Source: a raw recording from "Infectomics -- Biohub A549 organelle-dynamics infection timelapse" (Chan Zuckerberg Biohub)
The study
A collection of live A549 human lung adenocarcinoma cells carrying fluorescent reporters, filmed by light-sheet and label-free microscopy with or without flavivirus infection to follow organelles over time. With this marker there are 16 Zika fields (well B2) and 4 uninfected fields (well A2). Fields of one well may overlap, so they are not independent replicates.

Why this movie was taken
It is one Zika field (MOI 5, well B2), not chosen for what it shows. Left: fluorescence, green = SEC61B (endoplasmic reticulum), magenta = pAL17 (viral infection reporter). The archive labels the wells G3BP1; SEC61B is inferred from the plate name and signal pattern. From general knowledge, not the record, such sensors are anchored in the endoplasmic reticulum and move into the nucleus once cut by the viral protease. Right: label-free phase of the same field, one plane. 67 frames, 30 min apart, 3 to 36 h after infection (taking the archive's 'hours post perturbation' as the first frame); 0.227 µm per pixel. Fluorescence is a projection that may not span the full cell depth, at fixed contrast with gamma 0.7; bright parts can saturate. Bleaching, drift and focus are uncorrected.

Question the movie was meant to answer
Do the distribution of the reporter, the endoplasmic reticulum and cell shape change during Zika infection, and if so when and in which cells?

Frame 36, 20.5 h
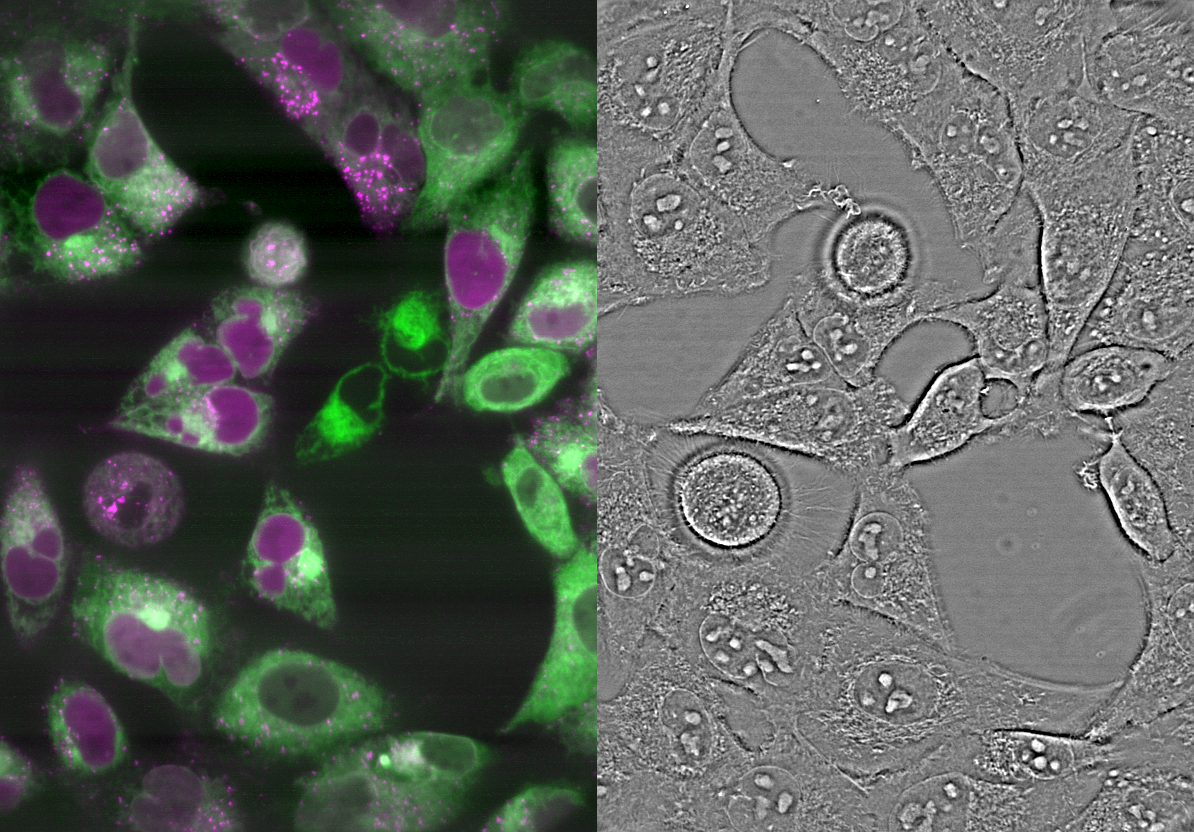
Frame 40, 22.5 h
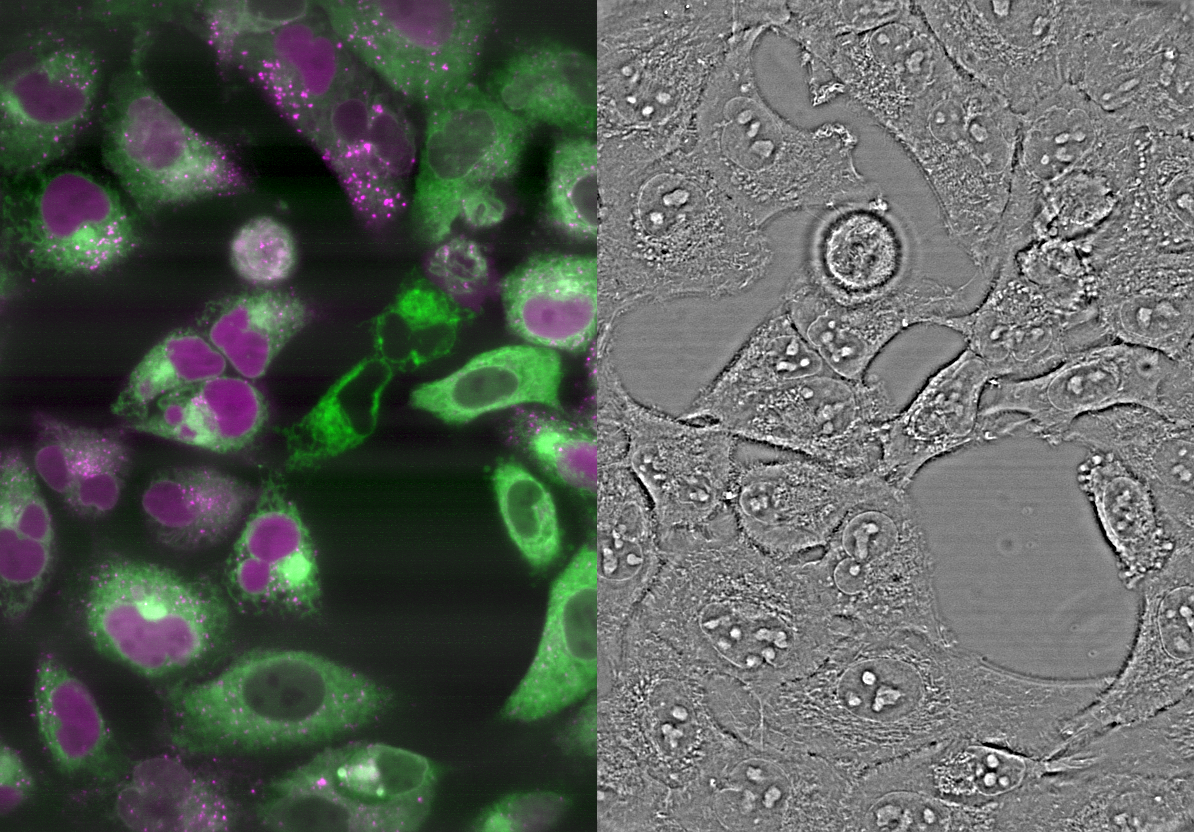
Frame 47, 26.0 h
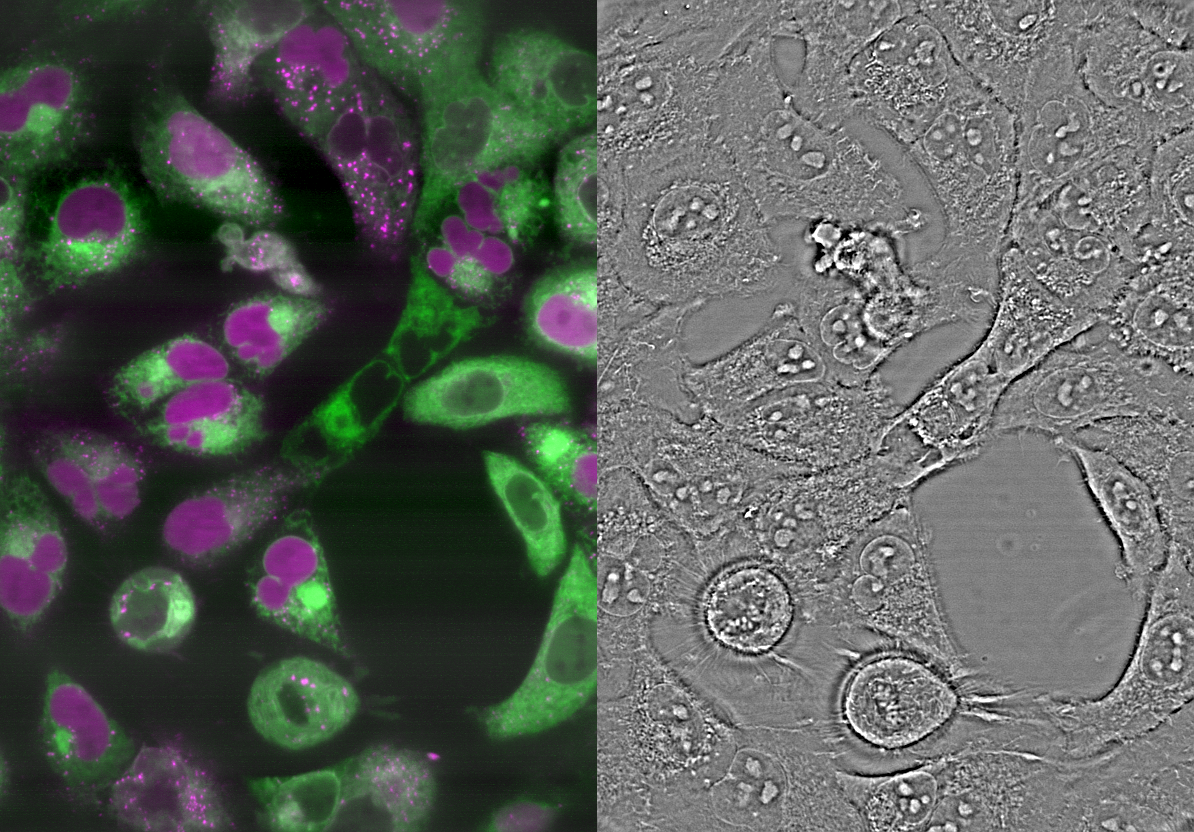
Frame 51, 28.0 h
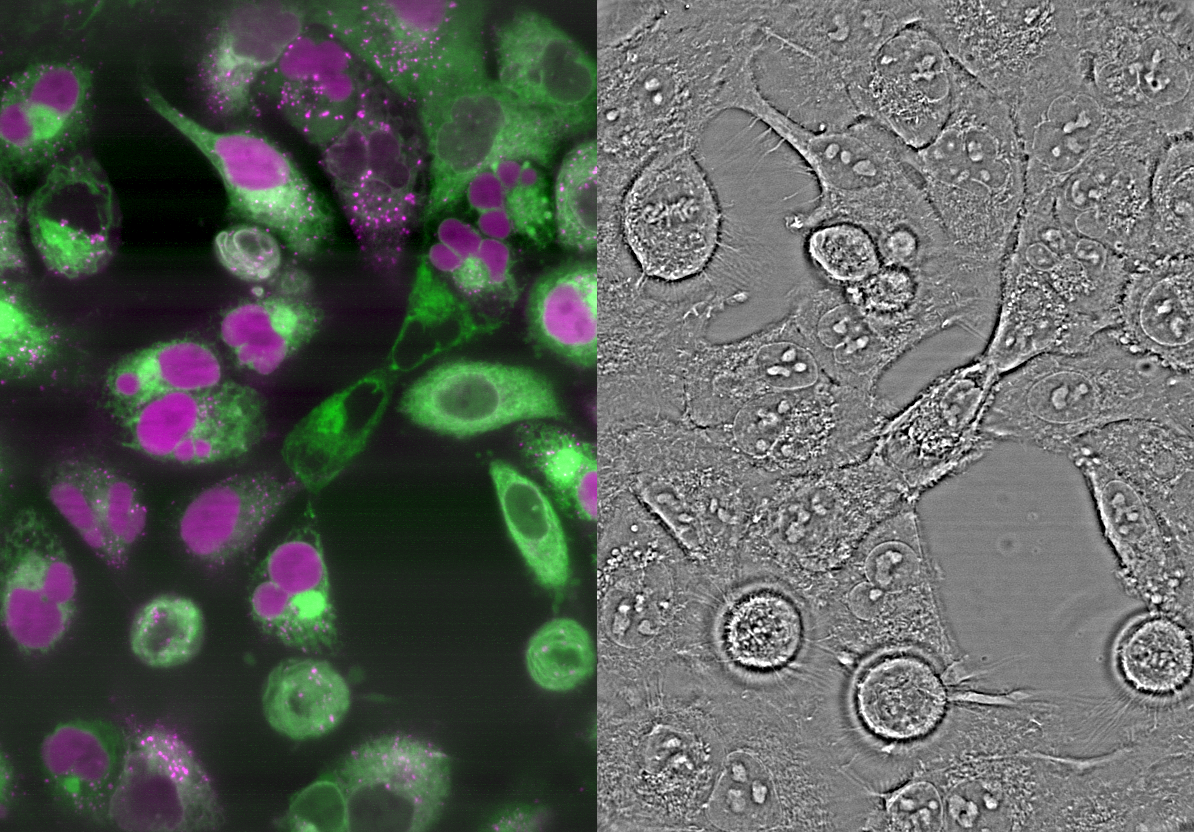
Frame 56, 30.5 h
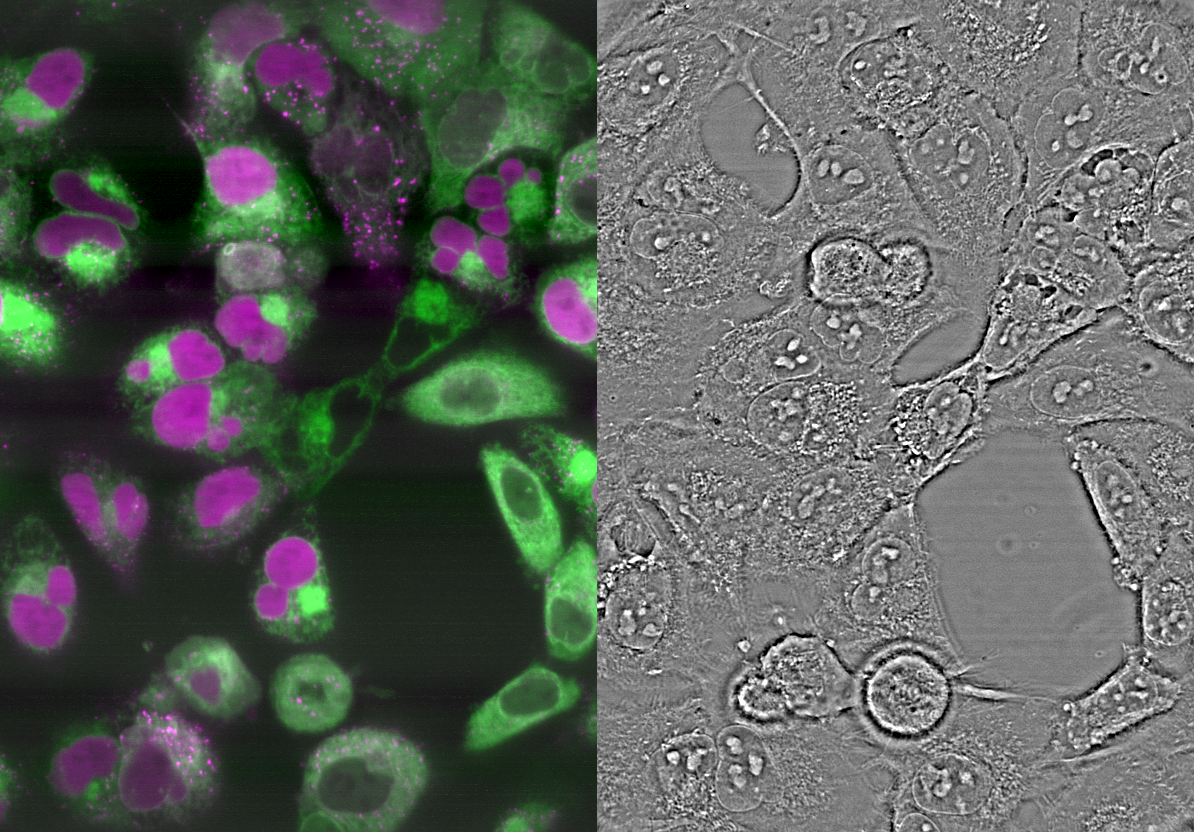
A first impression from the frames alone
Cells that enter mitosis with pAL17-rich nuclei and gathered ER rebuild fragmented nuclei, while dispersed-ER, reporter-poor cells rebuild single ones. Frames: the elongated cell has one smooth, pAL17-rich nucleus at 19-20.5 h and divides around 21-22.5 h. From 23.5-24.5 h both daughters hold several pAL17-filled compartments, arranged like petals around a juxtanuclear SEC61B mass, and they keep them to 36 h. The patch-bearing lower-left cell leaves a delayed mitosis with about three compartments in one body, and the late divider left of the upper gap re-forms elongated or lobed nuclei. The SEC61B-rich, reporter-poor pairs from about 18 h and 29 h instead re-form single, mostly oval nuclei. Knowledge: ER must be cleared from chromosomes for one nucleus to reassemble, and multipolar spindles also give multi-compartment nuclei. Inference: remodelled ER, or infection acting on centrosomes, may disturb nuclear reassembly. This would place the damage at mitotic exit rather than in slow deformation by the patch. Caveats: few cells; the earlier top chain division also gave folded nuclei; uninfected nuclei are often lobed; reporter filling makes lobes easier to see.

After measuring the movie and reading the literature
Multi-lobed daughter nuclei form in uninfected cells too
About two hours after division, 17 of 47 daughter cells in the Zika well and 13 of 36 in the uninfected well had a lobed or split nucleus, so the striking petal-shaped nuclei cannot be put down to infection on this evidence.

The tests that would name a cause could not be run: the movies have no DNA, spindle, centrosome or lamin marker. The test that could be run, the comparison with uninfected divisions, came out against the reader's contrast.

The chosen cell is real and striking. One smooth, reporter-filled nucleus enters mitosis with a mass of ER beside its chromosomes. The daughters' nuclei close as crescents, separate within one to two hours into three or four petals around an ER hub, and stay so for about 11 hours; phase shows the same bodies.

The same happens without virus. Uninfected cell D4 goes from one smooth nucleus to about four petals around ER; P1 gives two-bodied daughters, one lasting about 16.5 hours. I scored shuffled, ER-channel crops from 45 divisions in three infected and two uninfected fields. Multi-compartment nuclei were 17 of 47 infected and 13 of 36 uninfected daughters. Restricting to mothers seen before mitosis gives 11 of 21 and 11 of 20 divisions. The numbers are small: a twofold difference either way is not excluded. The mother's nuclear reporter, its nuclear to cytoplasmic ratio and ER gathering did not predict the outcome. Low SEC61B brightness did, in both wells, but that was one of four predictors, and haze in bright cells may hide septa.

Some results go against my reading. Of the six most reporter-rich infected mothers, three scored multi-compartment, and two more look so in colour (M8, N1). M5 and M10, SEC61B-rich, do give single nuclei as the reader said. My ER-gathering measure is not specific to patches. Scoring was by one reader and only partly blind, and M4 and Q1 are probable errors.

The plainest account is a baseline habit of these cells, of a kind described when telophase asters and membranes obstruct the closing nucleus (PMC7072206; PMC4350100). What is new is only the count here. Zika-induced multipolar spindles (PMC5303270) may apply to single cells such as the three-body one, but no spindle is visible. Projection can join or separate lobes falsely in both wells; rims and phase argue against it for the focal cell.

One lead is left. In four of four hand-picked cells with a growing ER patch, lobes persisted or deepened over 8-12 hours; of six uninfected cells three smoothed, two persisted and one was unclear. That would put any viral effect after mitosis rather than in it. It is unblinded, from one well per condition, and only two of the four were scored multi-compartment at two hours. Clustering of Zika replication vesicles at the MTOC in A549 is published (PMC13288479) and may be the patch.

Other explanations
1) Remodelled ER disturbs nuclear reassembly (reader). For: focal cell, ER mass through mitosis and petals around it; possible 5/6 above. Against: equal rates; 3/7 gathered mothers; N1 lobes precede its bright patch (frames 14-18 v 24 on). About 12% as main cause; needs patch-positive mothers in all fields.
2) Zika-induced multipolar spindles (published in other cells, PMC5303270). For: three-body lower-left cell. Against: focal cell makes two daughters; equal rates; spindles not visible. About 5% overall, possible for single cells.
3) Infection stops lobes smoothing or deepens them later. For: patch-bearing M2, M7, N1, Q4 keep or deepen lobes over 8-12 h (4 of 4). Uninfected: 3 of 6 merge or smooth (D4, D7, P8), 2 persist (P1, P2), 1 unclear (D10). Against: hand-picked, unblinded; only M2 and M7 of the four were scored multi-compartment at 2 h, and D7 was only notched; patch-free infected Q5 persists. About 25%; compatible with the baseline account.
4) Projection or visibility. Lobes joined out of plane can look separate, overlapping ones can look merged, and the projection may miss depth. It could change counts, and SEC61B-bright haze could create the SEC61B trend. It cannot explain the focal petals alone (ER rims, phase nucleoli), and it acts in both wells.

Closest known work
Nearest opened: PMC7072206, excess TPX2 in RPE-1 gives doughnut nuclei around persistent asters and trapped Golgi at mitotic exit, with some binucleated control cells. Same: the nucleus closes around polar membranes. Differs: overexpression, no virus. PMC4350100 (opened): YB-1 knockdown gives lobulated G1 nuclei in HeLa through telophase microtubules. Left as new: only a count of such nuclei in these A549 reporter cells with and without Zika; no paper on an A549 baseline was found.
PMC5303270 (opened): Zika gives extra centriolar foci and multipolar spindles in HeLa and CHME-5; here no spindle marker and no infected excess seen.
PMC9066052 (opened): ER ensheathes misaligned chromosomes, giving micronuclei; SEC61B imaging, no infection.
PMC9640912 (opened): ER-anchored protease reporter in DENV, ER signal rises; passages read do not treat nuclear re-formation.
PMC13288479 (opened): Zika and WNV replication vesicles cluster at the MTOC in A549; possible identity of the patch.
Abstract only: PMC10754076, PMC13672370.

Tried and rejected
Duplicated frames and saturation: none, and about 1% or less of pixels at frames printed (three movies). Black frames of field_A_2_001001 and defocused frame 7 of field_A_2_000001 were avoided. Predictors without effect: nuclear pAL17, nuclear/cytoplasmic pAL17, ER gathering; nuclear/cytoplasmic pAL17 above 1 gives 2/4 v 9/17. Not run, no calls left: second scorer, corrected re-score of M4, M8, N1 and Q1, remaining fields, field-overlap check, scoring of mothers' own lobes, blinded late-time score.

